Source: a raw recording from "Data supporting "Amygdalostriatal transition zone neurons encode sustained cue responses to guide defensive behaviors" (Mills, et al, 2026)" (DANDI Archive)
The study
The authors record from the amygdalostriatal transition zone (ASt), between the amygdala and the tail of the striatum, in freely moving mice. They ask how its neurons represent threat and reward cues and how this relates to defensive behaviour. Most recordings use a reward-tone and shock-tone task; this one belongs to a contextual fear conditioning set, in which mice were imaged in conditioned and control contexts.

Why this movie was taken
It samples Drd1a-expressing ASt neurons in male Drd1a-Cre mouse K047 (about P60) in the conditioned context (Context A) on day 4. A head-mounted one-photon Miniscope images a calcium indicator (not named) that brightens when a neuron is active. Left: fluorescence, mostly out-of-focus glow, fixed contrast. Right: local change from each pixel's baseline (30th percentile in this clip), smoothed over space and 3 frames, diffuse background subtracted; active cells are bright spots, paired light and dark edges are residual motion. 178 frames, 0 to 59.57 s, about 0.34 s apart, each averaging 5 raw frames; the excerpt starts 167 s into the recording. Motion-corrected by the authors; no bleaching correction stated. No stimuli are logged; the mouse's behaviour is not shown. Scale not recorded; orientation uncertain.

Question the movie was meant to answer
Does activity of Drd1a-expressing ASt neurons change while the mouse is in the conditioned context, and if so where, when and for how long?

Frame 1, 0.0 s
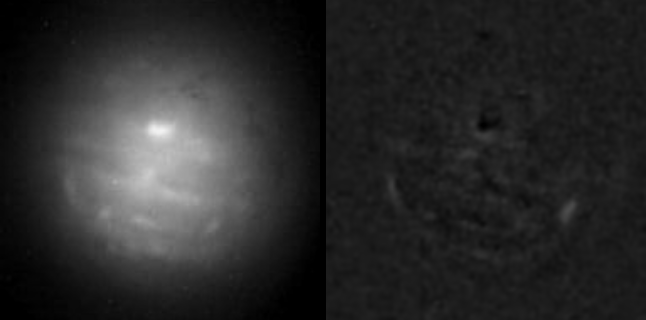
The neurons being filmed are Drd1a-expressing cells of the amygdalostriatal transition zone, most of them probably D1-type spiny projection neurons, which are GABAergic. In striatum generally, such cells rest at hyperpolarized potentials and need glutamatergic input (cortical, thalamic or amygdalar) to spike [PMC12844889]; dopamine acting on D1 receptors makes them more responsive [PMC3585935]. Spiking opens voltage-gated calcium channels, and the indicator reports the calcium rise, lagging and outlasting the spikes. The experiment asks whether a context previously paired with shock recruits these cells without any logged cue, and whether recruitment is scattered, clustered or sustained.

At this moment the population is largely quiet, with most of the field near its own baseline. The clearest exception is an elongated source on one lower flank, above baseline without a dark partner, so probably an active cell stretched by optics near the lens edge. A thinner curved source on the opposite flank is weaker and partly what a slight tissue shift would draw there, so it is not secure. The brightest source in the raw fluorescence is not clearly active: its baseline-subtracted signal is dark with a faint light rim, which fits slight displacement, though lower calcium than later is possible. Raw brightness alone reflects indicator level, depth and out-of-focus glow as well as activity. With no behavioural record, this quiet cannot be tied to freezing or movement.

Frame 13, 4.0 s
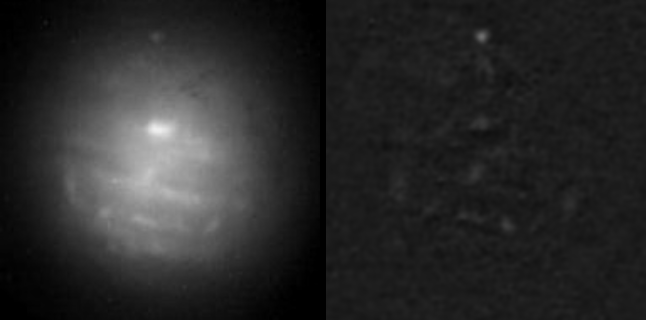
The Drd1a neurons are firing one after another rather than as a group, each with a brief calcium transient. One flank source already active at the start brightens to a peak near 0.7 s, then fades almost to baseline, which supports the earlier reading of it as an active cell. A neuron above the brightest source peaks near 1.3 s and another, across the field from it, near 2.0 s; both have largely faded by 3.4 s. By 4.0 s a compact cell at the far upper margin has switched on, visible in raw fluorescence too.

Each rise probably reflects a short spike burst, with the slower decline set by calcium clearance and indicator unbinding; the 3-frame smoothing blurs exact onsets. Staggered timing suggests separate excitatory drive to individual cells rather than one shared surge, though this sequence alone does not show a circuit order. The brightest source also brightens, peaking near 2.4 s and fading by 3.7 s. Its paired edges show some displacement, but its total light rises as well, by more than the shift predicts, so a small transient in that neuron is likely.

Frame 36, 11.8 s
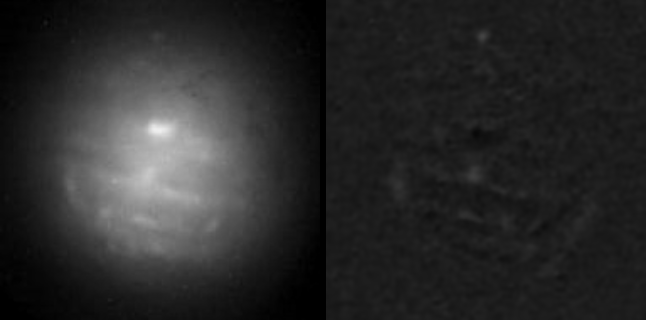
The Drd1a neurons keep firing in a scattered relay: different cells take turns, and some fire again. The upper-margin cell decays from its 4.4 s peak to near baseline by 6.7 s, then is active again at 11.8 s, which suggests renewed drive rather than a lingering transient. A new cell above the brightest source is on by 8.1 s, strongest at 8.4–8.8 s and gone by 10.4 s. A thin curved line runs out from it at 8.4 s, perhaps a calcium-filled neurite. Over the same period a long, narrow source on the lower flank rises and slowly fades. It could be one cell stretched by the lens edge or a labelled process, so its overlap with the new cell may be coincidence.

A central source peaks at 4.4–4.7 s, fades to baseline, and rises again to a similar height at 10.4 s, also visible in raw fluorescence. Tissue displacement puts paired edges across the field then, but accounts for little of the central signal, and two weaker sources beside it rise in the same frame, an early hint of shared drive. A small cell just below the brightest source fires near 5.7 s and again near 9.8 s. The brightest source mainly shows displacement edges, with perhaps a weak transient at 9.4–9.8 s. No sustained population activation appears.

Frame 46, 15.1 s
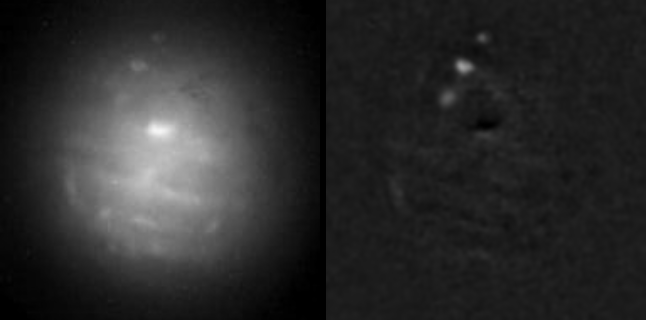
Three neighbouring Drd1a neurons are now active together near the upper margin, the first clear local overlap in what had looked like a scattered relay. The upper-margin cell strengthens at 12.5 s, dips by 13.5 s and recovers by 14.5 s. The neuron just below it switches on around 13.5 s and climbs to its strongest by 15.1 s, when it also shows in raw fluorescence; a third, closer to the brightest source, follows by 14.1 s. Their climb over about a second suggests repeated spiking, with calcium added faster than it is cleared. They rise while tissue displacement is small and lack dark partners, so firing is the better explanation. In dorsal striatum, nearby projection neurons often fire together; shared excitatory input is plausible here, but one overlap could be chance.

Earlier, a lower-flank cell fires briefly, bright at 12.5–12.8 s and near baseline by 14.1 s, as the central source also fades. The brightest source's dark edge and light rim still favour displacement. Most of the field stays quiet.

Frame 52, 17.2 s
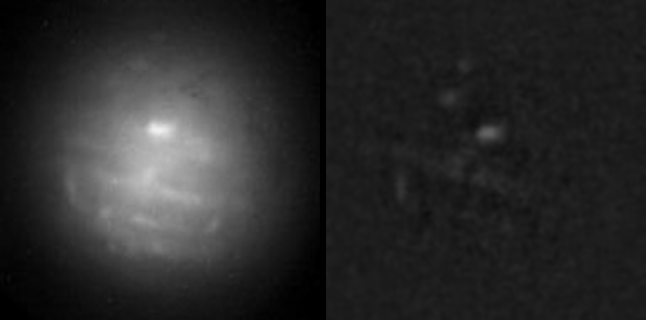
The local cluster of Drd1a neurons has stopped firing together, and its members fall away at different rates. The upper-margin cell is near baseline by 16.2 s. The neuron closest to the brightest source fades about as fast, while the one between them declines gradually and is still faintly visible at 17.2 s. The slower cell probably started with more calcium or fired a few late spikes as its neighbours went quiet. The nearest neuron then brightens weakly again at 17.2 s, so the three overlapped for only a second or two and did not settle into a sustained joint state.

The brightest source loses its dark edge by 16.5 s, and its change signal turns positive at 17.2 s as a compact patch without an obvious dark partner. Its raw fluorescence, however, is no brighter at 17.2 s than at 16.8 s. Because the change signal blends neighbouring frames, this patch does not yet show that the neuron is firing. A faint source just below it is weakly active at 16.5–16.8 s, probably a small transient in a separate cell.

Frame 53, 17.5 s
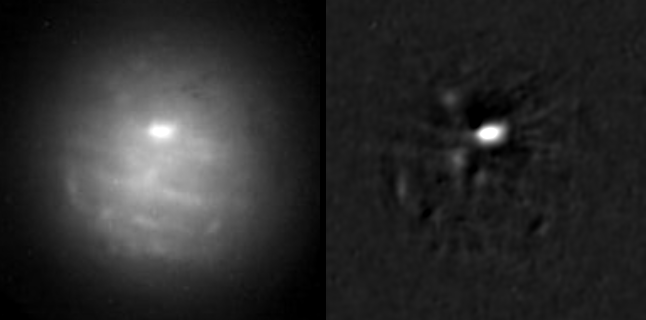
The Drd1a neuron at the brightest source has begun to fire strongly, just as the tissue shifts under the lens. Its raw fluorescence was unchanged at 17.2 s and now jumps within one 0.34 s frame. Summed over the whole cell, its light rises too, which a sideways shift would not produce, so calcium entry is the main cause. The shift is real: the source sits slightly lower and to one side, small dark and light edges appear across the lower field, and a dark lobe opens along the cell's upper edge. A head movement could cause it, but behaviour is not shown. The 17.2 s patch belongs to this same rise, spread backward by smoothing.

The neuron above the source brightens again in the same frame, where displacement predicts no change, so two neighbours are probably driven together. A patch below and to one side of the bright cell also appears and is likewise unexplained by the shift; it could be a third active cell or scattered light. A second, fainter patch below and the elongated flank signal are about what displacement alone would draw. No population-wide activation is evident.

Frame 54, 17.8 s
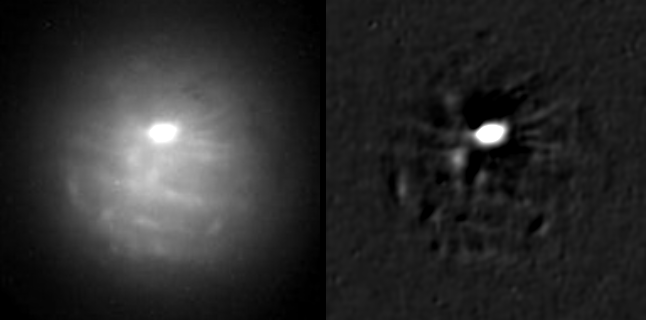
The Drd1a neuron at the brightest source is now firing strongly, its calcium having built up over about 0.6 s since 17.2 s, when the raw signal was still flat. It brightens and broadens in the raw fluorescence itself, and its light beyond the saturated core more than doubles between 17.5 and 17.8 s. The steep build-up fits a spike burst adding calcium faster than pumps and buffers remove it, although display saturation hides the peak of the core. The dark area now lies below as well as above the cell, as subtracting its own spreading glow would produce. The tissue shift is also at its largest here, and paired edges lower in the field, including the elongated flank signal, follow it.

The patch below and to one side more than doubles. The measured shift predicts no such brightening, so a neighbouring neuron joining in is likely, though scattered light could contribute. Fine lines radiating from the bright cell brighten briefly too, perhaps calcium-filled dendrites or shifted vessel edges. The neuron above fades. This is strong activity in one cell with perhaps one neighbour, not population-wide recruitment.

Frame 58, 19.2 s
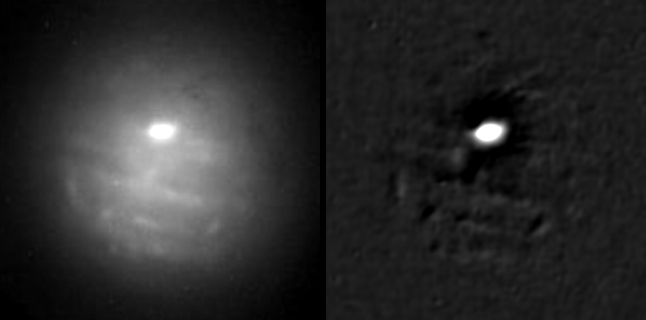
The Drd1a neuron at the brightest source stays strongly active through this interval, but its calcium is already falling from a peak at about 18 s. The core remains saturated at 19.2 s, hiding any change there; its unsaturated margin, however, dims by roughly a third between 17.8 and 19.2 s, and the raw patch narrows too. So the apparent plateau is a limit of the display. The smooth decline fits one large burst followed by clearance and indicator unbinding, though tapering spikes could still be slowing it. Paired edges lower in the field weaken while this signal persists, which strengthens the case for firing over displacement.

The patch below and to one side peaks at 17.8–18.2 s, then falls to about a quarter by 19.2 s, with a decay near one second like that of single-cell transients elsewhere in this field. The shift does not account for it, so a neighbouring neuron's briefer transient is the better reading, with scattered light still possible. The neuron above is near baseline, and the elongated flank signal fades as the tissue settles, so activity is narrowing to one cell rather than spreading through the population.

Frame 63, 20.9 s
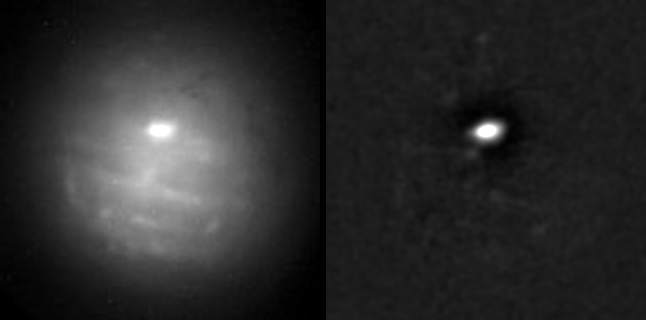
The Drd1a neuron at the brightest source is slowly losing calcium, but remains well above baseline about 3.5 s after its rise began. Its saturated core shrinks steadily from 19.2 to 20.9 s, and the unsaturated margin falls to half its peak by about 20 s, with no visible second surge. This fits calcium being pumped out and the indicator unbinding after a strong burst, perhaps slowed by continued low-rate spiking: smaller transients elsewhere in this field halve in about one second.

Tissue displacement settles over the same interval: the paired edges lower in the field are nearly gone by 20.5 s, yet the cell's signal persists, now within a more even dark surround. This confirms that the neuron fired. The patch below and to one side has cleared by about 20 s, roughly two seconds after its peak, a time course expected of a brief transient in a neighbouring cell as much as of fading scatter.

A small spot just below the bright cell appears at 20.5–20.9 s where the tissue shift predicts nothing, so another neuron has probably fired weakly. A faint spot near the upper margin at 20.9 s is too weak to judge. The sustained response remains confined to one cell.

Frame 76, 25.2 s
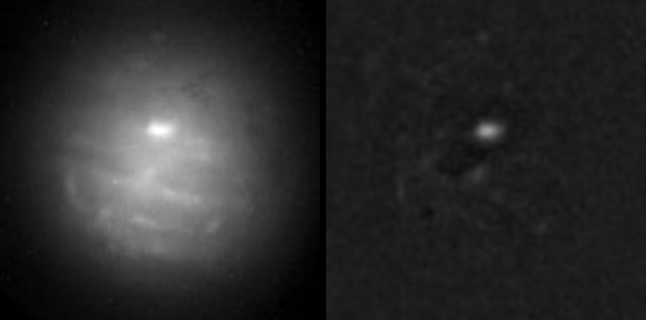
The Drd1a neuron at the brightest source is finally clearing its calcium. Its saturated core shrinks through 23.9 s, then drops visibly below saturation by 24.6 s and dims further at 25.2 s, still above baseline about 8 s after onset; its unsaturated margin falls about threefold over this interval. Other cells here faded within one to three seconds, so a single brief burst is a less likely cause; tapering spiking or an unusually large calcium load probably prolonged it. No second surge is visible.

The upper-margin neuron fires twice, peaking near 21.2 s and again near 23.6 s, dimming between. Small displacement edges are present at both times, but the spot is compact and the shift predicts no change there. A neuron above and to one side of the bright cell appears briefly at 21.2–21.5 s. The small cell just below it strengthens again at 22.2–22.9 s while the bright cell declines, which scattered light from the bright cell would not do, so it is probably a separate neuron. Activity is returning to sparse, mostly weak firing without population-wide recruitment.

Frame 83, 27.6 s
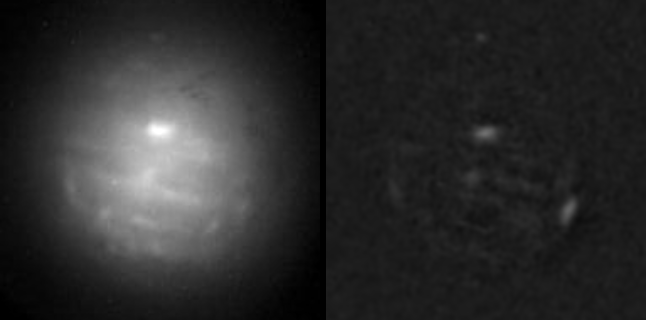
A small group of Drd1a neurons probably fires together, the clearest local coactivity since the upper-margin trio. The central source below the brightest cell and two sources beside it switch on within one 0.34 s frame at 25.6 s and peak near 25.9 s. The two are nearly gone by 26.9 s, while the central one fades more slowly, suggesting a larger calcium load. The same three rose together more weakly at 10.4 s, so a shared excitatory input is plausible; a single deep source scattering light to all three spots is the main alternative. The tissue slips slightly sideways as they start, but a shift of that size would draw almost nothing at these spots, so displacement is not the cause. The dark area between them fits subtraction of their shared glow. It is not evidence of inhibition.

Activity then moves elsewhere: the upper-margin cell is active at 26.3–26.9 s, and from 26.9 s the elongated lower-flank source that was active at the start of the excerpt fires again. The brightest neuron keeps clearing calcium, still above baseline about 10 s after onset; below saturation it falls with a time constant near 3 s, against roughly one second in most other cells. Recruitment remains local and brief.

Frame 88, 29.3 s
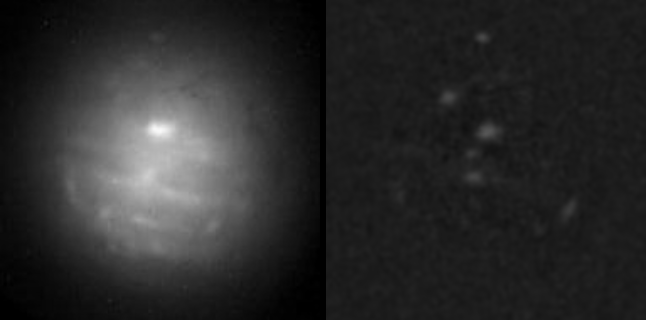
Several Drd1a neurons fire in quick succession, so their calcium signals overlap more widely than before, although the field as a whole stays quiet. A neuron just below the brightest cell switches on at 27.9 s, peaks near 28.3 s and is almost gone by 29.3 s. As it fades, the central source below it rises again, strongest near 28.9 s, so these are probably two separate cells. The upper-margin cell brightens at 28.6–28.9 s, and a neuron above and to one side of the brightest cell follows at 28.9 s.

Because the onsets spread over about a second and calcium outlasts spiking, the overlap need not mean synchronous firing. Shared excitatory drive reaching cells at different times is possible, but so are independent inputs. The displacement edges weaken as these compact spots rise, which favours firing.

The elongated flank source decays after 27.9 s. The brightest neuron remains above baseline about 12 s after onset; its decline is shallow here, so occasional spikes may be sustaining its calcium.

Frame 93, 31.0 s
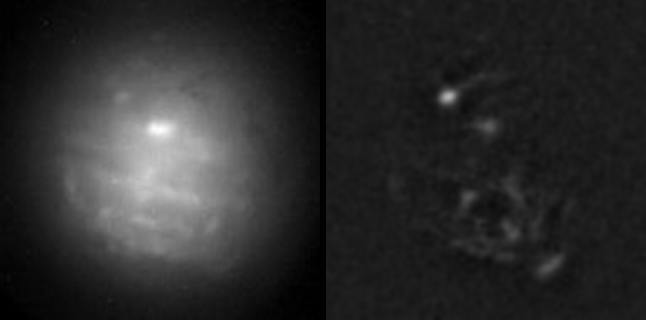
One Drd1a neuron, above and to one side of the brightest cell, now fires strongly after a brief lull. Its weak earlier transient has nearly cleared by 30.0 s, so the climb from 30.3 to 31.0 s reflects fresh drive, probably a spike burst, and the cell also appears in raw fluorescence from 30.6 s. A thin curved line brightens with it, strongest in the raw signal at 30.6 s as the cell switches on. The same line appeared when this cell fired at 8.4 s, and the tissue shift is small now, so it is probably a calcium-filled neurite rather than a shifted vessel edge.

The previous sequence ends first: the neuron just below the brightest cell is gone by 29.6 s, and the upper-margin and central sources fade by about 30.3 s. An elongated lower-flank source then rises from 30.6 s.

Patches around a dark core also appear across the lower field at 30.6–31.0 s. Sideways displacement of the measured size would produce none of them; several cells, out-of-focus activity beneath them, or a focus change remain possible. The brightest neuron falls closer to baseline by 30.6 s, then brightens again at 31.0 s without a matching shift, so a small renewed burst is likely.

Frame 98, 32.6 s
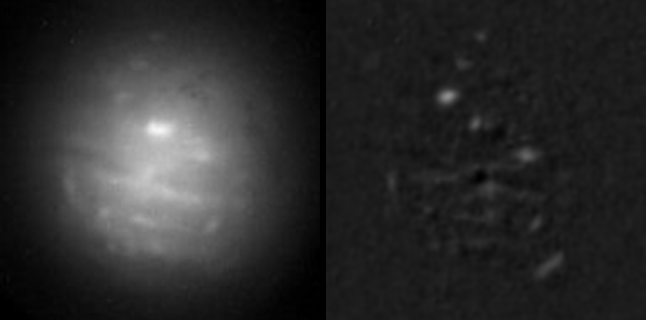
The Drd1a neuron above and to one side of the brightest cell holds its strong response for about a second, peaking near 31.6–32.0 s, then declines by 32.6 s, so its spiking has probably slowed enough for clearance to win. The thin curved line weakens early, then returns faintly near 32.0 s as the cell makes its second rise. A line that follows the cell's rises and fades faster than its body fits a thin neurite, which clears calcium quickly, better than a vessel edge. The patches around the dark core die away over about a second, as calcium transients do; the sideways shift stays small, so it does not explain them, though a focus change could.

As the strong cell peaks, the upper-margin neuron and the one just below it become weakly active from 31.6 s. These are the three that overlapped near 15 s, so shared local drive is again possible, but the overlap could be chance. The brightest neuron's small second rise, highest at 31.3 s, has nearly returned to baseline by 32.3 s; its later light and dark halves are probably displacement.

A compact source below it, on the opposite side from the strong neuron, rises at 32.3–32.6 s and shows in raw fluorescence. It is probably a newly firing cell, though returning displacement makes its size uncertain.

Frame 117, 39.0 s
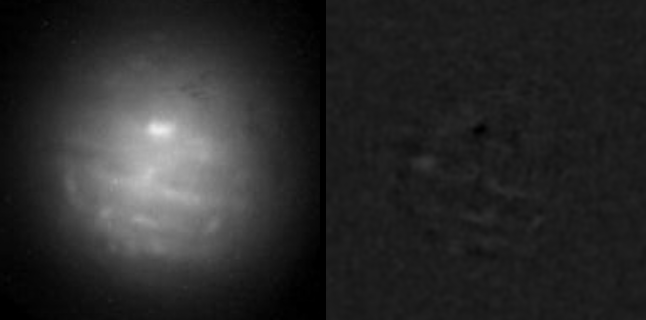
The Drd1a population falls into its quietest stretch so far, as the last transients clear and little new firing replaces them. The strong neuron above and to one side of the brightest cell is almost at baseline by 33.7 s. The compact source on the opposite side fades then and is gone by 34.7 s, a brief rise and decay that supports the earlier reading of a firing cell. The elongated lower-flank source clears more slowly, by about 35.7 s. Excitatory drive probably dropped below what these cells need to spike; inhibition could contribute but cannot be seen here.

Weak activity then returns: the upper-margin neuron rises briefly at 38.0 s, and faint, diffuse patches appear in the lower field at 38.0 s and on the flank opposite the compact source at 39.0 s, perhaps deeper, out-of-focus cells. The brightest neuron shows no renewed firing. Its light-dark pair gives way to a mostly dark spot, which fits residual displacement, low calcium or both. Without behaviour, this lull cannot be linked to freezing.

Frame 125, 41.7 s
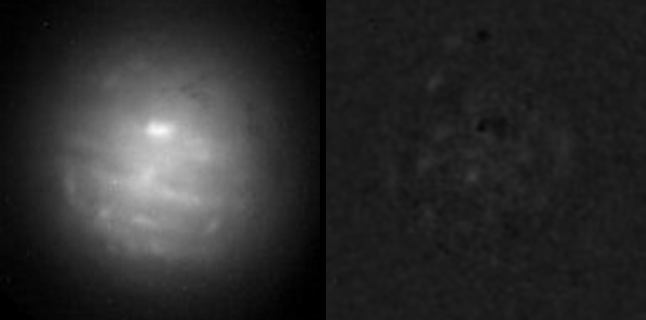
A single Drd1a neuron on the lower flank breaks the lull, probably with a short spike burst. The cell is undetectable at 39.0 s, on by 39.4 s, brightest at 39.7–40.0 s, when it also stands out in raw fluorescence, and almost cleared by 41.4 s. Its compact shape, fixed position and lack of a matching dark partner favour firing; it is at the site of the cell that fired at 12.5–12.8 s. The faint streaks nearby are more likely residual displacement.

As its calcium clears, weak activity passes to other cells. The diffuse flank source from 39.0 s strengthens slightly, fades by 40.7 s and brightens again at 41.4 s, supporting a real source there. The central source and a fainter patch between the flank and the brightest cell are also up at 41.4 s, and all three weaken by 41.7 s. These are the same three positions that rose together at 25.6 s and, weakly, at 10.4 s, so recurring shared drive is more likely than chance, with one deep source scattering light to all three still possible.

The brightest neuron shows no convincing firing. Dark spots there and at the upper margin could mean displacement or below-baseline calcium, and do not demonstrate inhibition.

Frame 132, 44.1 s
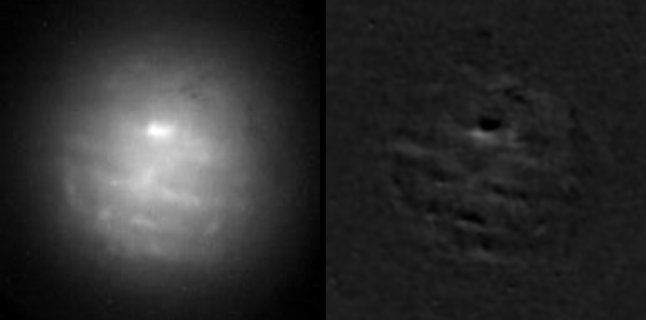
The Drd1a neurons stay mostly quiet while the tissue shifts slowly beneath the lens. Dark upper edges and light lower edges build together around the brightest cell and many lower-field structures from 42.4 to 44.1 s, a shared direction that separate neurons would be unlikely to produce, and a single small displacement reproduces them. A gradual change in head posture or strain on the brain could cause this, but behaviour is not shown. The out-of-focus glow also rises by about 3% across the field, a little more around the brightest cell. Background subtraction removes this, and it could come from focus, blood flow or diffuse activity in out-of-focus Drd1a cells, so quiet here means few resolved cells firing.

The light patch beneath the brightest cell is not good evidence of firing: unlike the response from 17.8 s, it grows only alongside a stronger dark partner. The dark lobe could also include lower calcium, but does not show inhibition.

The flank and central sources fade by about 42.4 s, ending their brief overlap. The small cell just below the brightest one rises from 42.1 s, peaks near 42.7 s and is mostly gone by 43.4 s. Displacement predicts nothing at its position, so this is probably a brief transient in the neuron seen there at 28.3 s.

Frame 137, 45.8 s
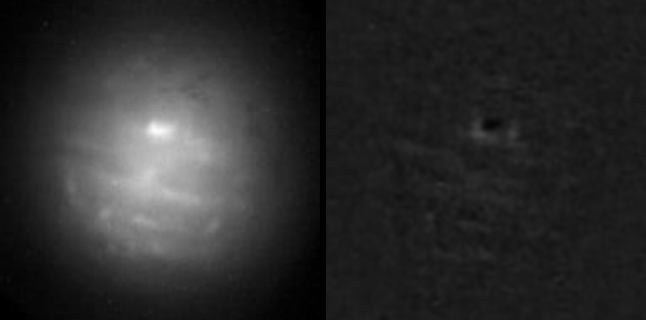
The Drd1a neurons remain quiet while the tissue settles back toward its usual position. The paired edges across the lower field weaken together from 44.4 s and are nearly gone by 45.8 s, with no compact cell emerging as they clear. The diffuse glow peaks near 44.8 s and falls with them. This supports the earlier reading of a shared, slow displacement, and suggests that it was not hiding much firing by resolved cells; a linked change in focus, blood flow or diffuse activity would explain the glow.

The brightest neuron behaves differently: its dark centre outlasts most of the edges elsewhere, shrinking and fading only by 45.8 s, and the light patch beneath it becomes a weak rim along both sides and below. The sideways shift is nearly over by then, so it does not explain the rim. The cell's light summed with its rim is not reduced, which fits a slight loss of focus spreading its image better than a fall in calcium, although the broad glow around it makes that sum uncertain. Nothing here requires inhibition. The small light spot beside it has a counterpart on the other side, so it is probably part of this rim, not a new active neighbour.

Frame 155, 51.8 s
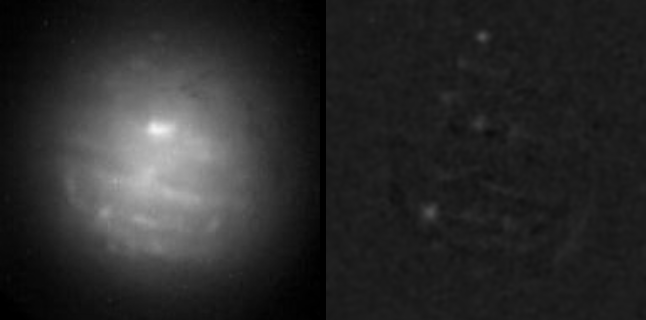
The Drd1a neurons leave their lull through another burst of local coactivity: the upper-margin cell, the neuron just below it and a third nearer the brightest cell are all active by 47.5 s. All three climb steeply between 47.1 and 47.5 s, peaking within about half a second of each other. They occupy the positions of the trio that overlapped near 15 s and again near 32 s, which is suggestive of shared excitatory drive, though each also fires often without the others. The third clears by 48.8 s and is weakly active again at 50.8 s; the middle neuron fades more slowly. The upper-margin cell dims, then recovers by 49.8 s, suggesting renewed spiking.

A lower-field cell and a long, narrow source on the lower flank also peak near 47.8 s. The small cell just below the brightest one fires near 49.5 s. A further neuron above the brightest cell is on briefly at 50.8 s, while a lower-flank neuron peaks near 51.5 s, so recruitment remains scattered and sequential.

The brightest neuron shows no strong response, but a compact patch at its edge outlasts the dark centre, brightest near 49.5 s, and exceeds what the small sideways shift predicts. A weakly active neighbour or a residual focus change could explain it.

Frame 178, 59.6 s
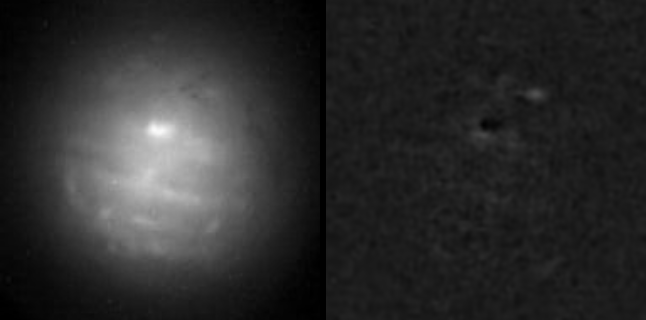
The Drd1a neurons end the excerpt as they began, firing sparsely and in turn. The upper-margin cell fires strongly at 52.2–52.5 s, is undetectable at 54.5 s and peaks again at 57.2 s, so it probably received fresh excitatory drive. The lower-flank cell clears its calcium by 54.5 s, when a compact flank neuron and an elongated source on the opposite lower flank are on instead. The compact cell fades within a second. A second elongated source, farther out along the same flank, takes over from 55.9 s, peaks at 56.2 s and declines to a trace by 59.6 s. At 59.6 s a neuron above and to one side of the brightest cell switches on; by position it is the one that fired near 1.3 s, not the strong one of 31 s, which stays silent.

The central source brightens at 55.9 s amid displacement edges that predict little of its rise, so a brief transient is likely. The brightest cell's light-above, dark-below pair at 55.9–56.9 s matches the measured shift and has reversed by 59.6 s, so displacement explains this late pair; the patch at its edge near 49.5 s exceeded the shift and stays unexplained.

Within this minute, recruitment of resolved cells was local and mostly brief; linking it to conditioning needs control-context and behavioural data.

